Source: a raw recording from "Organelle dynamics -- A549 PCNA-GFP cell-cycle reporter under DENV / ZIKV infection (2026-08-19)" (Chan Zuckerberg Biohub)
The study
Live A549 human lung adenocarcinoma cells, endogenously tagged with PCNA-GFP, were left uninfected (well B2) or infected at MOI 5 with dengue (B3) or Zika virus (B4), with 25 fields filmed per condition. Seeding was 70,000 cells per well. Imaging was in 3D on the mantis label-free and light-sheet microscope.

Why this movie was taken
It is one dengue field in a collection made to follow organelle and cell-cycle dynamics under infection; nobody chose it for what it shows. Left: PCNA-GFP fluorescence (white), a reporter of S-phase replication foci. Right: label-free phase of the same field, one plane. No channel reports which cells are infected. 67 frames, 30 min apart, from 5 to 38 h after infection, so infection precedes the first frame; 0.227 µm per pixel. Fluorescence is a projection that may not span the cells' whole depth, shown at fixed contrast with gamma 0.55; the brightest parts can saturate. Bleaching, drift and focus are uncorrected. Fields of one well can overlap and are not independent replicates.

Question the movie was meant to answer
How, if at all, do the PCNA pattern, cell division and cell appearance change over time in a dengue-exposed culture, compared with uninfected and Zika-infected wells?

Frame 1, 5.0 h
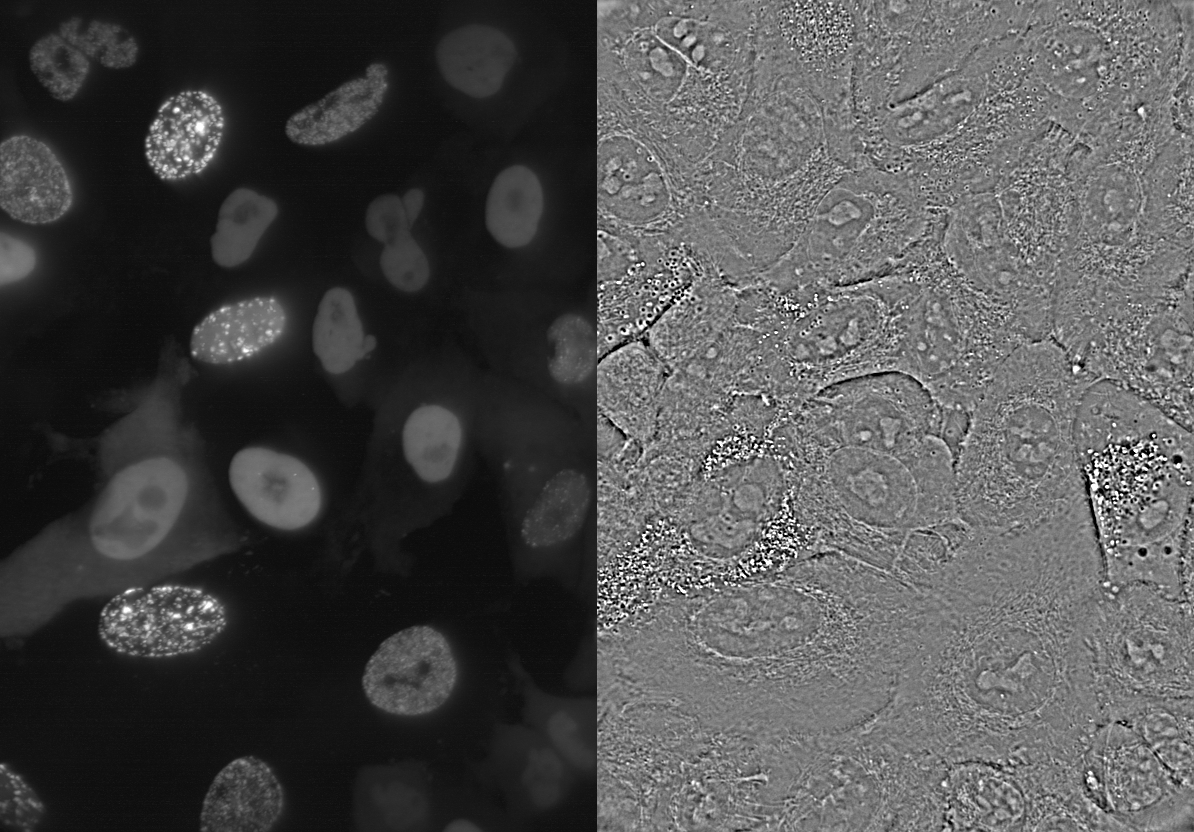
These A549 cells carry GFP on their own PCNA, the sliding clamp that encircles DNA and holds polymerases at replication forks. PCNA is diffuse in G1 and G2 nuclei. In S phase it collects into foci, typically fine and numerous early on, when euchromatin is copied, then at the nuclear and nucleolar edges, and finally as fewer, larger clusters over late-replicating heterochromatin. Dengue virus replicates its RNA in the cytoplasm on remodelled ER membranes, so any effect on the nuclear cycle would be indirect, for example through stress or interferon signalling. The experiment asks whether S-phase progression, division or cell appearance changes.

At 5 h the culture is cycling asynchronously. Several nuclei show fine PCNA speckling around dark nucleoli, as in early S; others have bright coarse foci, and one has discrete large foci over a diffuse pool, probably late S. Many are smooth, so G1 or G2 cannot be told apart yet; one bright smooth nucleus keeps a few tiny spots, perhaps finishing replication. No clear mitosis is visible. Phase shows spread, attached cells with distinct nucleoli; a few are packed with granules or vesicles, and some nuclei are lobed. With infection unmarked and no earlier frame, neither can be attributed to dengue.

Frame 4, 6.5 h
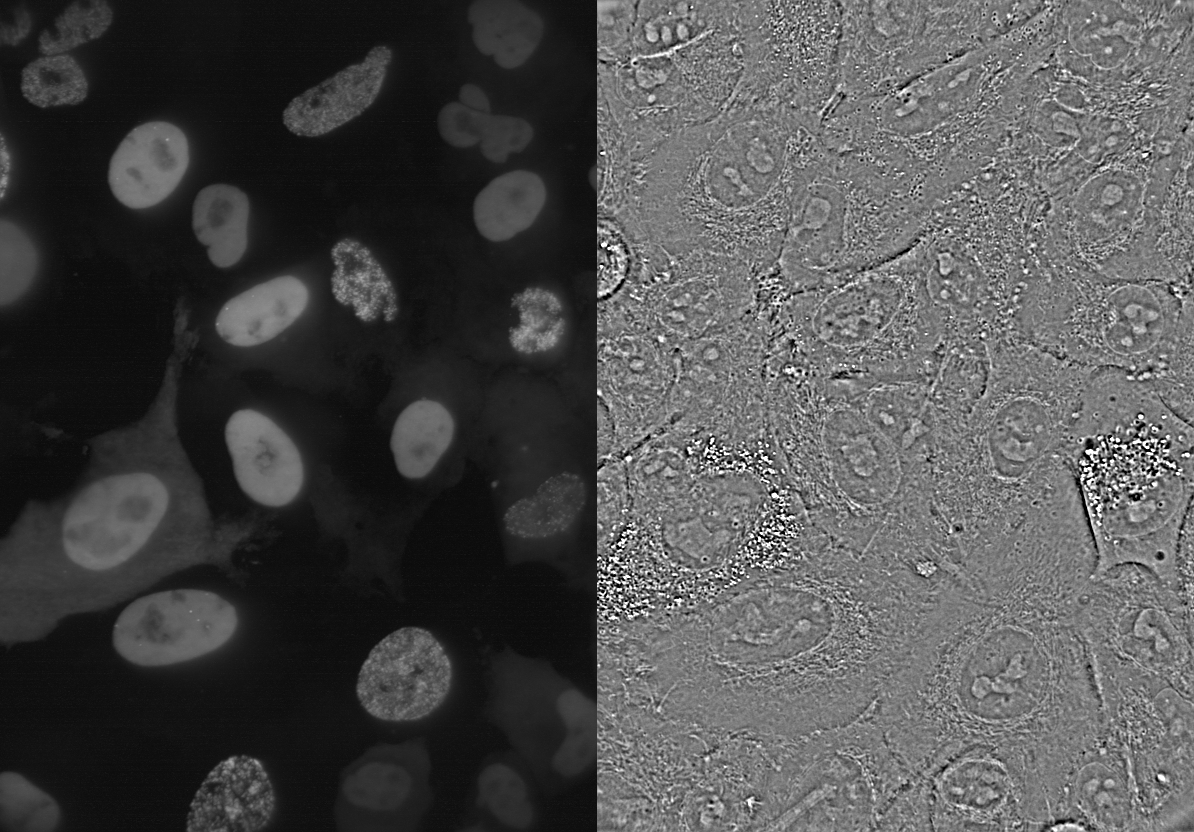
Cells are crossing both boundaries of S phase, so replication is starting and finishing at this stage of the dengue-exposed culture. Two nuclei with coarse PCNA foci build larger clusters by 5.5 h, then drop to scattered spots at 6.0 h and an almost smooth pool at 6.5 h, while a third, already at discrete foci, clears sooner. This is late heterochromatin replication ending: as forks terminate, PCNA is unloaded from DNA (ATAD5 drives this in other work) and returns to the nucleoplasm, which brightens. These smooth nuclei are now G2. The bright nucleus with tiny spots also lost them, supporting the earlier reading.

Conversely, a smooth nucleus with a small bleb gains faint speckles at 5.5 h and dense foci by 6.0 h, marking G1 exit; the bleb's DNA appears to replicate too. At the field edge, a cell rounds up by 6.5 h as its PCNA spreads into a larger, dimmer disc, probably mitotic entry with nuclear envelope breakdown. Nothing here shows replication arrest, though infection remains unmarked.

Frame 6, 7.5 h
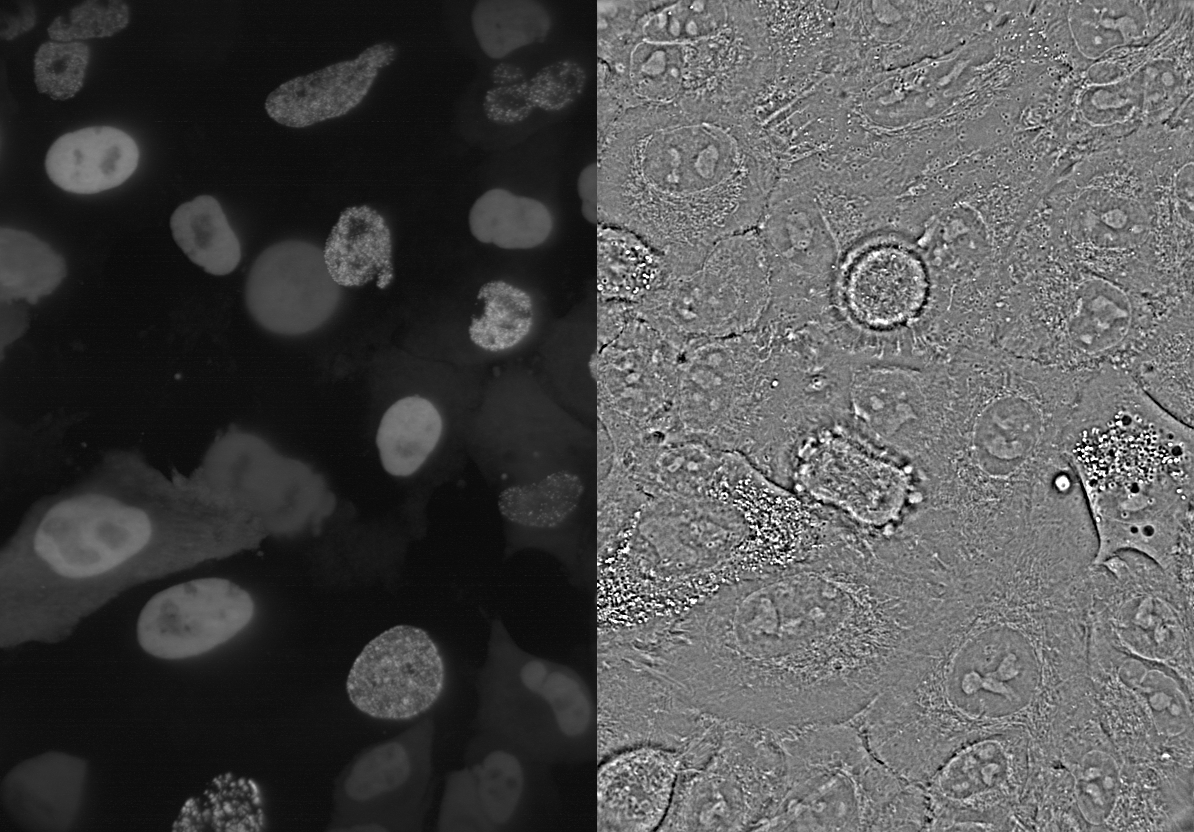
G2 cells are now entering mitosis, so the dengue-exposed culture can still pass the G2/M boundary. One bright, smooth nucleus is intact at 7.0 h, but by 7.5 h its cell is a sphere ringed by fine retraction fibres and PCNA fills it evenly. The nuclear envelope has probably broken down, mixing nuclear PCNA into the cytoplasm; the dimming fits dilution better than protein loss. Its neighbour shows an earlier step: the nucleus dents and its nucleolar gaps fade at 7.0 h, as in prophase, then PCNA spreads through a retracted, blebbing cell by 7.5 h. That cell is elongated, but without a chromosome marker, rounding and early anaphase cannot be separated. Another cell at the field edge is also rounding as its PCNA dims, probably the same transition.

S-phase entry continues too: a dim, multilobed nucleus, smooth at 7.0 h, has foci in its lobes by 7.5 h, so they start replicating roughly together. No completed division is clear yet.

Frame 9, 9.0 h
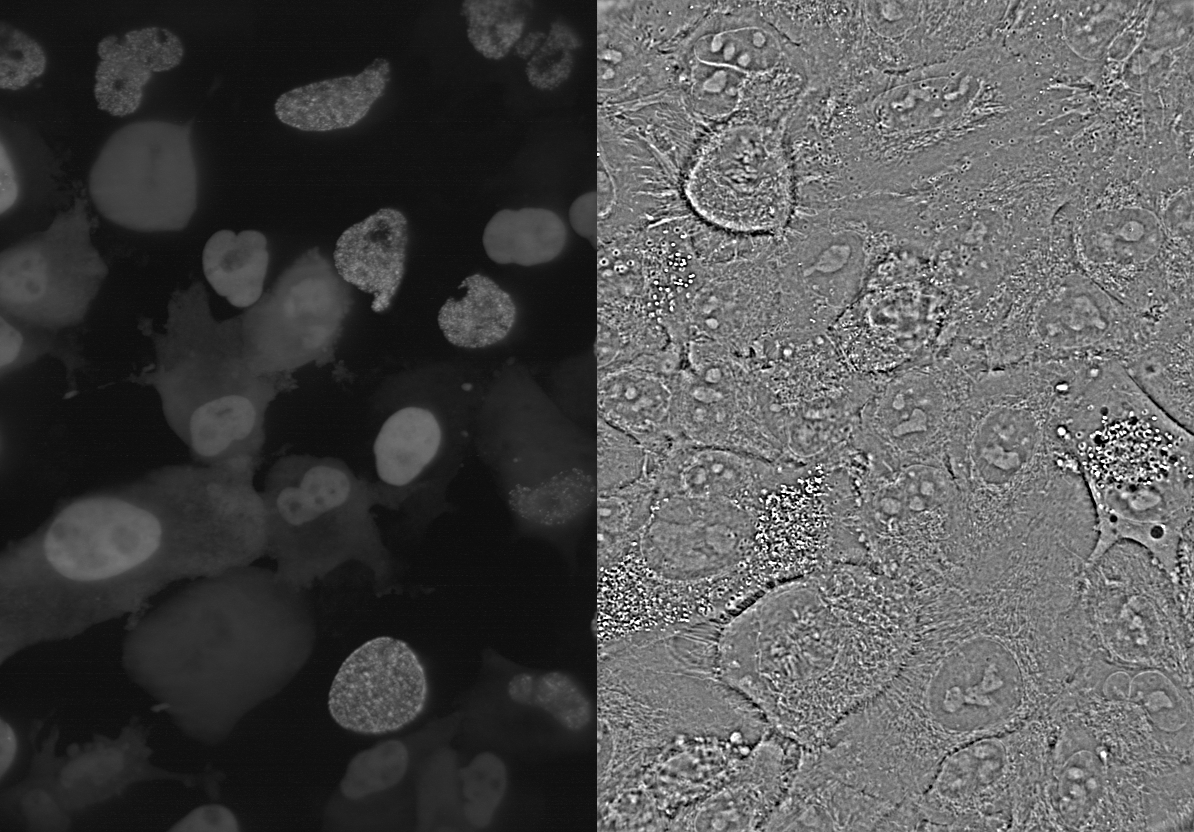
Division is now being completed in the dengue-exposed culture. The elongated, blebbing cell splits into two by 8.0 h, so it was probably already in anaphase at 7.5 h. PCNA, spread through the cytoplasm, begins concentrating in both daughters' nuclei at 8.0 h. By 9.0 h they are distinct, with nucleolar gaps and ruffled, respreading cytoplasm, as expected when rebuilt envelopes resume nuclear import. The dim edge cells follow a similar course, probably also dividing. The spherical cell shrinks, then flattens with faint nuclear PCNA, but only one outline is clear; a daughter stacked above it or failed cytokinesis are both possible.

Two more smooth nuclei, intact at 8.5 h, have released PCNA through retracting cells by 9.0 h. A faint dark bar in one is probably aligned chromosomes excluding PCNA.

Elsewhere, two smooth nuclei gain S-phase speckles and one loses its coarse foci, so replication still starts and finishes normally in these cells, whose infection status is unknown.

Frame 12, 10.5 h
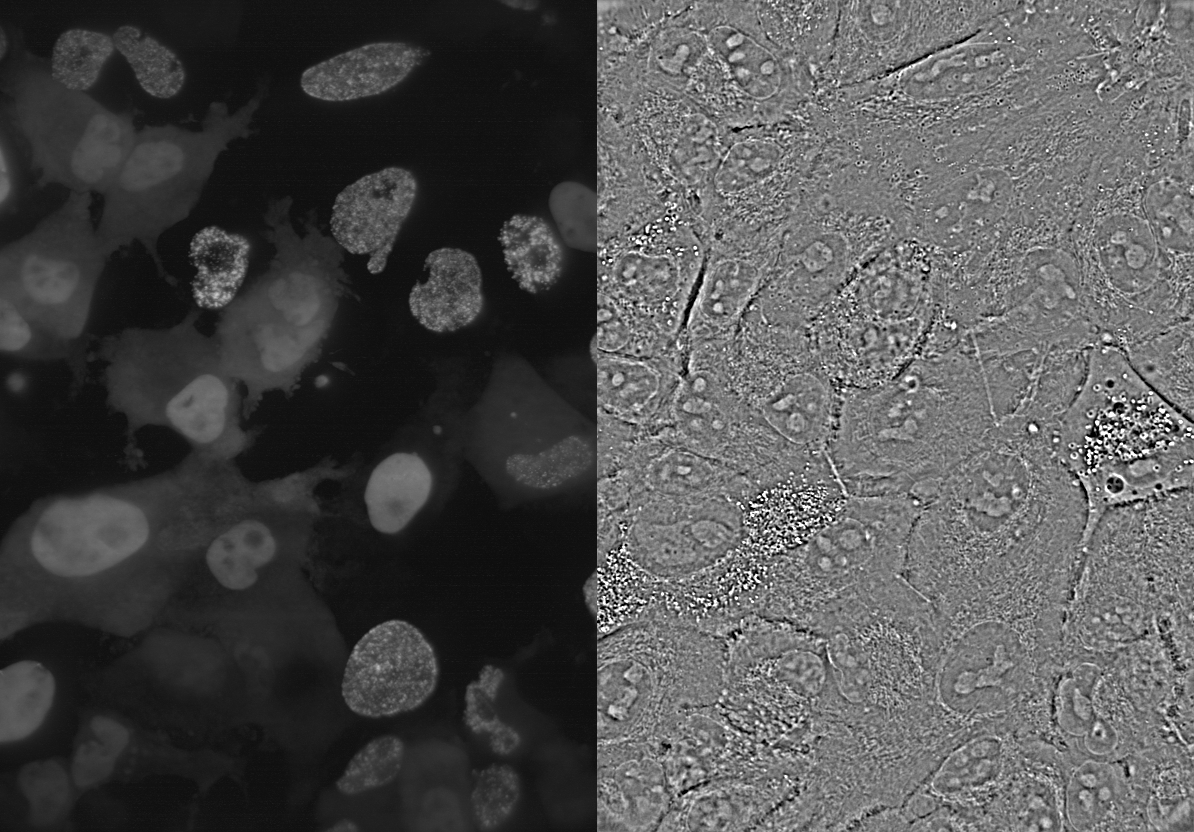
Both cells that had released their PCNA at 9.0 h have now divided, so this dengue-exposed culture still completes anaphase and cytokinesis. The cell with the dark bar becomes two rounded daughters by 9.5 h, supporting a metaphase plate. By 10.5 h they have flattened, with nucleolar gaps and PCNA concentrating in their nuclei. The larger, dimmer cell splits amid vigorous blebbing, and its daughters respread with little nuclear PCNA visible. The formerly spherical cell now shows two nuclei within what looks like one outline, so its chromosomes did separate; a binucleate cell or overlapping daughters both remain possible.

Meanwhile, at least four smooth nuclei gain PCNA foci, probably starting S phase. In two, foci appear at 10.0 h and turn bright and coarse by 10.5 h as free PCNA is loaded onto chromatin.

Phase also reveals a rounded cell with a chromosome plate at 10.0 h but almost no PCNA-GFP, so the reporter alone would undercount divisions.

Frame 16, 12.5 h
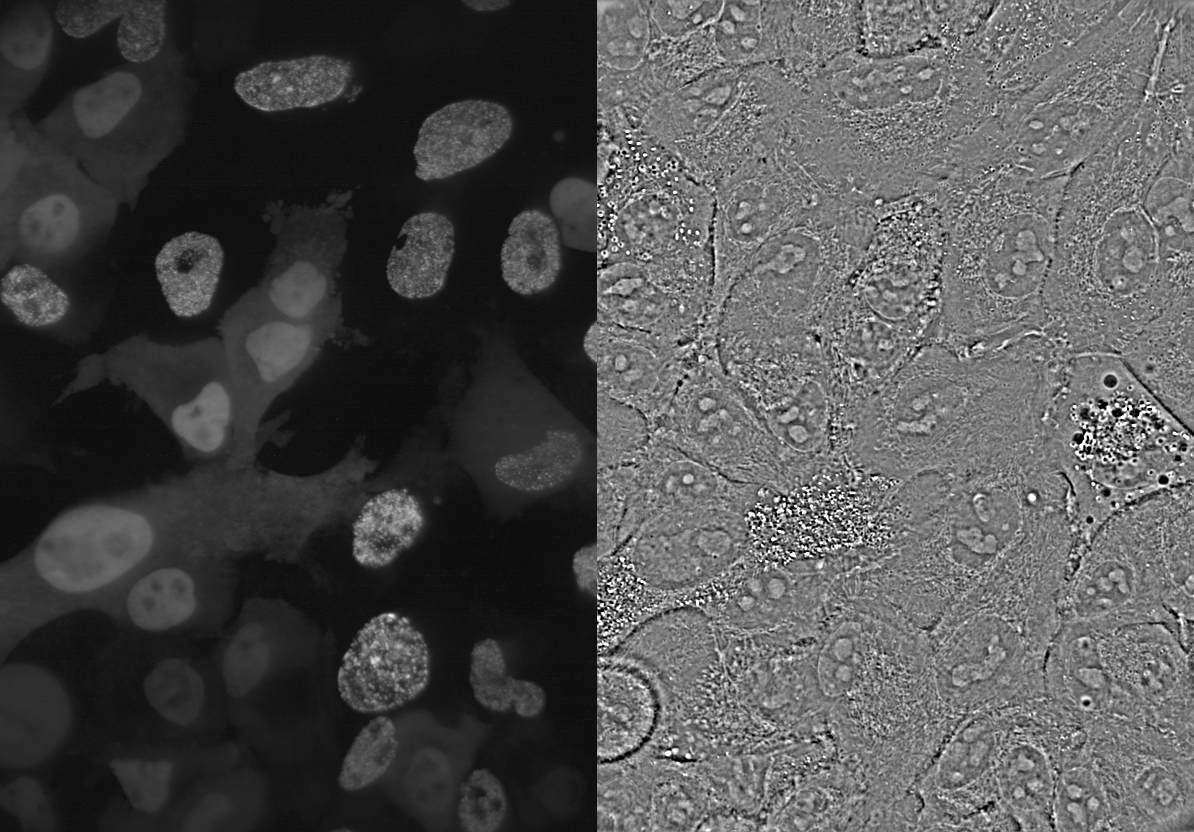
S phase is both starting and maturing in this dengue-exposed culture. The smooth nucleus near the centre begins to speckle at 11.0 h and fills with bright coarse foci by 11.5 h, so PCNA loads onto chromatin within about an hour. Two nuclei that were coarse at 10.5 h become finer and more even by 12.5 h, so coarse foci alone do not mean late S. The large nucleus below gains bigger clusters instead, suggesting advance toward late-replicating domains.

Another G2-like cell, with its nucleus intact at 12.0 h, becomes a sphere with dispersed PCNA by 12.5 h, marking mitotic entry. The dim cells that had divided now show distinct nuclei as import resumes. The two-nucleus cell still shares one outline, favouring failed cytokinesis without excluding overlap.

The granular cell accumulates dark, probably fluid-filled vacuoles, while its crescent nucleus keeps PCNA foci. Vacuolation therefore coexists with an S-phase pattern; stress, fluid uptake or infection could each cause it.

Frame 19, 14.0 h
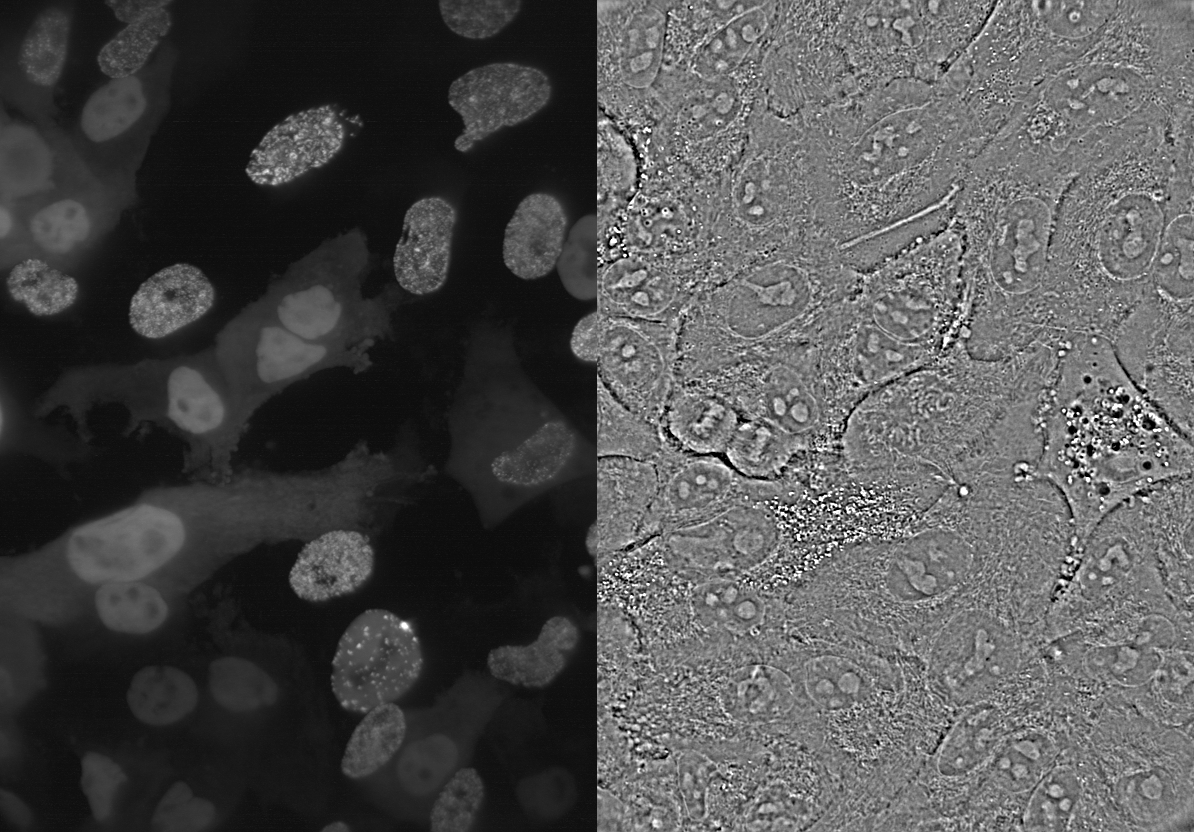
S phase is running to completion in this dengue-exposed culture. The large nucleus that was gathering bigger PCNA clusters resolves them into discrete bright foci by 13.5 h, then keeps only scattered spots over a smooth pool at 14.0 h. This confirms late S: most forks have terminated and PCNA is returning to the nucleoplasm within about 30 min. The smaller coarse nucleus above it becomes finer and more even, while the elongated nucleus near the top builds larger clusters, with foci also in small fragments beside it that may be micronuclei. A smooth nucleus near the upper corner gains speckles, probably entering S phase.

Phase shows a cell with little PCNA-GFP dividing by 14.0 h: two rounded, touching daughters each contain a chromosome band, as in late anaphase or telophase. The sphere from 12.5 h is no longer visible, so its outcome is unresolved. The binucleate-looking cell still shows no boundary between its smooth, probably G1 nuclei, further favouring failed cytokinesis. The vacuolated cell stays attached and retains its foci.

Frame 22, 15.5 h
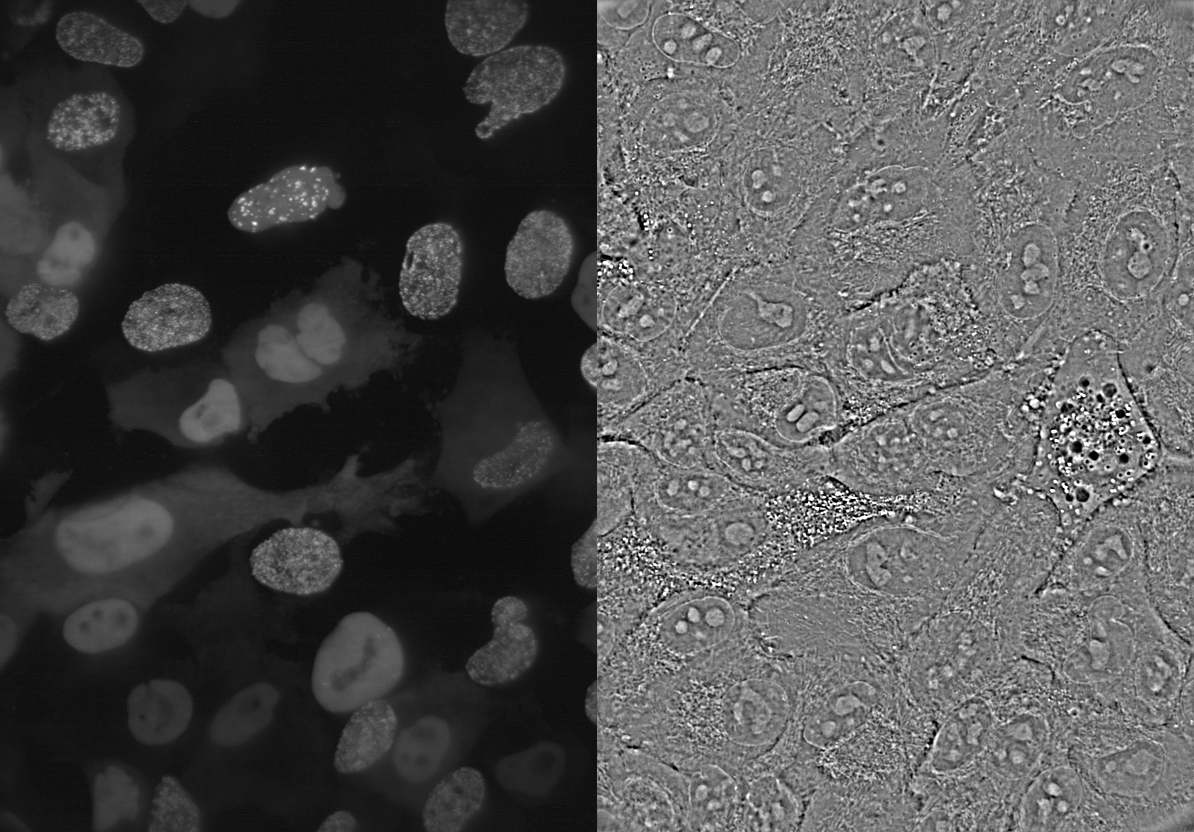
S phase is ending in some cells while others start it, so this dengue-exposed culture is still cycling. The large late-S nucleus is almost free of spots by 14.5 h and then stays smooth, marking G2. The elongated nucleus near the top follows: its PCNA gathers into larger, brighter clusters through 15.0 h, then by 15.5 h only discrete foci remain over a brighter diffuse pool, as most forks terminate. PCNA also fills a smooth bulge where I had suggested micronuclei, so a nuclear bleb sharing the same pool now seems likelier. Conversely, a smooth nucleus in the upper corner gains foci by 15.0 h and brightens them by 15.5 h, marking S-phase entry.

Phase shows the previous PCNA-low daughters respreading and a second such cell dividing nearby. Its mottled, probably condensing chromatin at 14.0 h gives way to two rounded daughters by 14.5 h and flattened ones with nucleoli by 15.5 h, so mitotic exit is quick. The vacuolated cell now has larger vacuoles but keeps its PCNA foci.

